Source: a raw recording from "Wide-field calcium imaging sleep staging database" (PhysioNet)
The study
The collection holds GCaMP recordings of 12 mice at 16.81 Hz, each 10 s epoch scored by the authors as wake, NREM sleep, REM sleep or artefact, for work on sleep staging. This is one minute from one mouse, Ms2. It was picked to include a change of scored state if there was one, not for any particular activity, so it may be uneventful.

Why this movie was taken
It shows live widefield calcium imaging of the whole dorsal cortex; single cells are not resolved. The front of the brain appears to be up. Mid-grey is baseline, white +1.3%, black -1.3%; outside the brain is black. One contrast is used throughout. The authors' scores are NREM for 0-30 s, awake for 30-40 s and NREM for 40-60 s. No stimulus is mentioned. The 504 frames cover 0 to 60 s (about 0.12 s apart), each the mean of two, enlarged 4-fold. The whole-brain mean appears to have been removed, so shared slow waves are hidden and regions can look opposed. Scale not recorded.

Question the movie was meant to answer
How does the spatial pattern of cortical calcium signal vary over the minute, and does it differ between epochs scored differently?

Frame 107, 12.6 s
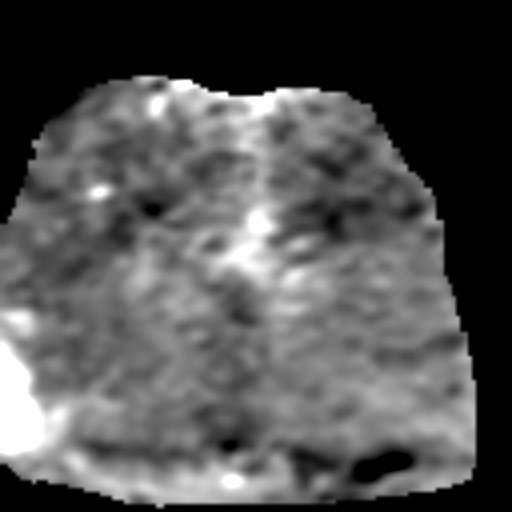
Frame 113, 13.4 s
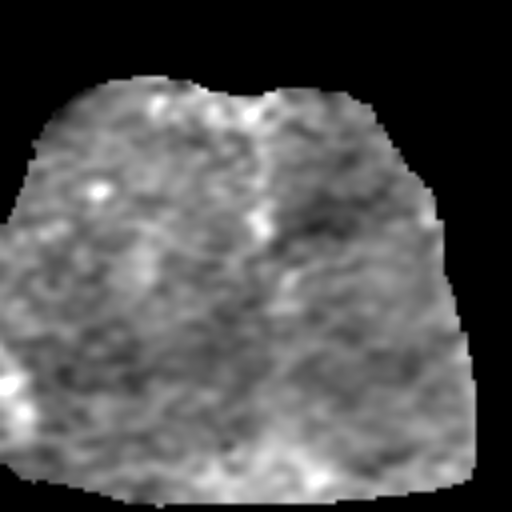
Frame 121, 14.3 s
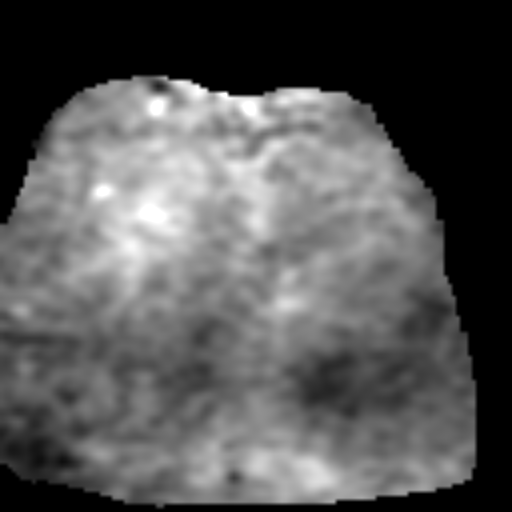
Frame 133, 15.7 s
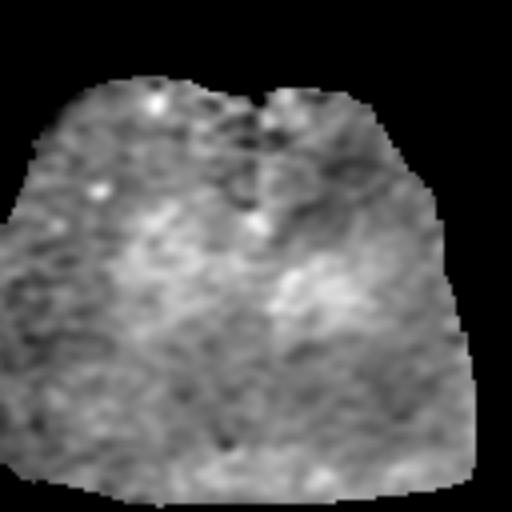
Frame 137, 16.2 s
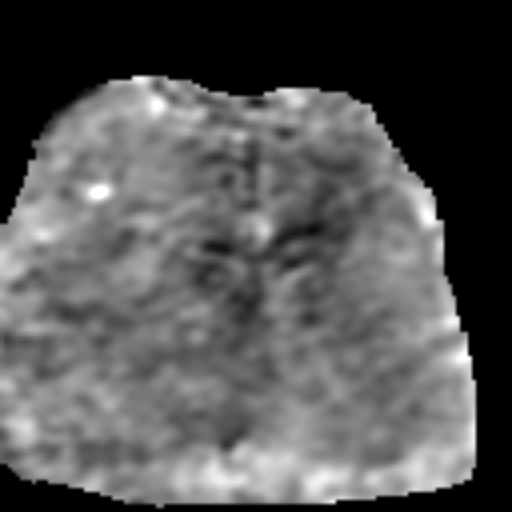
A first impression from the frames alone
The same abrupt disturbance occurs in NREM and in wake, and a one-sided sensorimotor focus follows about 2 s later both times. Frames: the 12.6 s (NREM) and 37.6 s (awake) patterns nearly match. Both show one saturated posterolateral margin, black patches at the posterior edge, a bright blob bridging the midline and a black frontal-motor spot. After each, the same hemisphere's sensorimotor cortex builds a strong focus (14.3 s; 39.2-40.4 s) with weak response opposite. Knowledge: movement can shift brain and vessels, and brief arousals interrupt NREM. Inference: the NREM event may be a twitch or micro-arousal that 10 s scoring missed, with the focus as cortical feedback or a rebound slow wave. If so, the disturbance is a useful marker and not just an artefact. There are only two episodes, and another focus (17.9-18.8 s) arose without an immediate disturbance.

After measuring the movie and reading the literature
Jolt-like image change, then a one-sided glow
In one minute from one mouse, a jolt-like image disturbance occurred once in scored sleep and once in scored wake, and both times the same one-sided cortical patch brightened about two seconds later, but three other abrupt events in this mouse's movies were not followed by it.

What would decide this could not be tested: no EMG, EEG, body video, reflectance or raw images were available. The wider counts also run against a rule: of 5 abrupt steps in three movies of this mouse, 2 were followed by a one-sided left focus.

A sleeping mouse twitches and wakes briefly, and a score given once per ten seconds will miss some of it. The question is whether this movie shows such an event and whether the cortex answers it.

The description holds. At 12.4-12.9 s (scored NREM) and 36.8-38.2 s (scored awake) nearly the same pattern appears abruptly: left posterolateral margin bright, right posterior edge dark, a bright blob over the midline. The maps correlate at 0.73. Opposite signs at opposite edges and repeated fine structure suggest displaced tissue and vessels, which is inference. The waking event is not a copy: it is double, and opens with a right-hemisphere focus.

After both, left sensorimotor cortex rises to 0.92% and 0.91%, 1.9 s from trough to peak, with about 0.3% opposite. Leaving out pixels with fine disturbance structure keeps about 0.8% against 0.2%.

Whether the two are linked is open. For: shifting the trace in time gives p about 0.01 and phase surrogates about 0.001, though the times and region were chosen after looking, and the second rise alone is at the 89th percentile. Against: of 4 strong one-sided foci, 2 had no disturbance, the 18.5 s one as strong and alike. The 57.7 s step was not followed by one. In fc11, 0 of 2 steps were; after the larger, scored awake, the rise was nearly bilateral (0.58 v 0.49%). In two other mice, 0 of 11 waking events gave an unusual left rise.

Processing matters. Averaging two frames cannot make a focus lasting seconds. Removing the brain mean probably makes the posterior darkening; plain subtraction cannot make a left-right difference, but pixelwise regression could contribute. Clipping understates the disturbance. A vascular share is possible, since arterioles constrict at NREM microarousals.

The nearest paper opened reports microarousals in mouse NREM and local arousals in somatosensory cortex, by electrical recording. What is left is a description of 2 events in one movie. I could not read the source paper.

Verdict: the sequence is there twice; movement is the likeliest cause of the disturbance; a sensorimotor response to it is unproven and did not repeat.

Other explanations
1. The focus is a recurring spontaneous pattern that followed both disturbances by chance, about 40%. For: 2 of 4 strong foci come without a disturbance, inter-map correlation 0.31-0.86, 0 of 2 in fc11. Against: shift tests p about 0.01, post hoc.
2. The focus is haemodynamic or a mechanical rebound (arteriole constriction after arousal, imperfect correction), about 20%. For: the disturbance's dark spot lies at the focus peak, and fine structure in the left box is inverted at 14 s (r -0.27, -0.46) and 18 s (-0.43, -0.59), within or just beyond the ordinary spread (-0.47 to 0.48). In Ms10 the margin flips sign after an event. Against: the broad focus survives removing such pixels, and full-map correlation with the disturbance is -0.13 to 0.22.
3. Processing. Mean removal probably makes the posterior darkening and front-back opposition. If a plain mean was subtracted, left-minus-right (0.6-0.7%) is unaffected; if a mean was regressed pixel by pixel, part of the sidedness could be made by it. The method is not recorded. 
4. The disturbance is itself neural, under 10%; the right focus at 36.9 s may be.
The remainder is the causal reading given above, about 35%, with overlap.

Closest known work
Nearest opened: PMC8291975 (opened). Mouse NREM is frequently interrupted by microarousals (16 s or less, with EMG movement), and local cortical arousals occur in hindlimb somatosensory cortex while scored sleep continues, more often after nerve injury. Same: brief or local arousal in NREM, somatosensory cortex. Differs: electrical recording. Left as new: only a description of 2 events in one widefield movie, displacement pattern then a one-sided focus at about 2 s, unproven as a rule.
PMC9941497 (opened): arterioles constrict at NREM microarousals; supports the haemodynamic rival. Differs: two-photon vessel diameter.
PMC7758068 (opened): body motion, whisking and EMG tracked with cortical haemodynamics through NREM, REM and wake. Differs: no calcium, small windows.
PMC10986998 (opened): widefield calcium; limb somatosensory areas best tell moving from resting, with laterality put down to individual differences. Differs: awake locomotion.
PMC13326863 (abstract only): whisking co-occurs with subtle whole-body twitches. Differs: auditory cortex, not described as sleep.

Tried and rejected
Against the reading: 0 of 2 fc11 steps gave a one-sided focus (8.1 s: L 0.58 v R 0.49%; 30.1 s: 0.45 v 0.55%); the 57.7 s step in fc1 did not either, L falling to about -0.36% first. In a check the fc11 rises ranked 96th, 61st and 41st percentile for L, 87th, 51st and 78th for left-minus-right. 0 of 11 in Ms7 and Ms10 (ROIs placed by geometry, not atlas).
Discarded: the first cross-movie template search rebuilt templates from each movie, replaced by a check. The frame-difference index missed the plain fc11 8.5 s event, so its negatives (including Ms4) do not count; a check uses a step detector that finds it. The random-pair p=0.004 of a check is superseded by the autocorrelation-preserving tests.
Rhythm of foci: no reliable peak. Focus as pure inverse of the artefact: rejected for its broad part. Duplicates: none. Not testable: EMG, EEG, reflectance, registration.

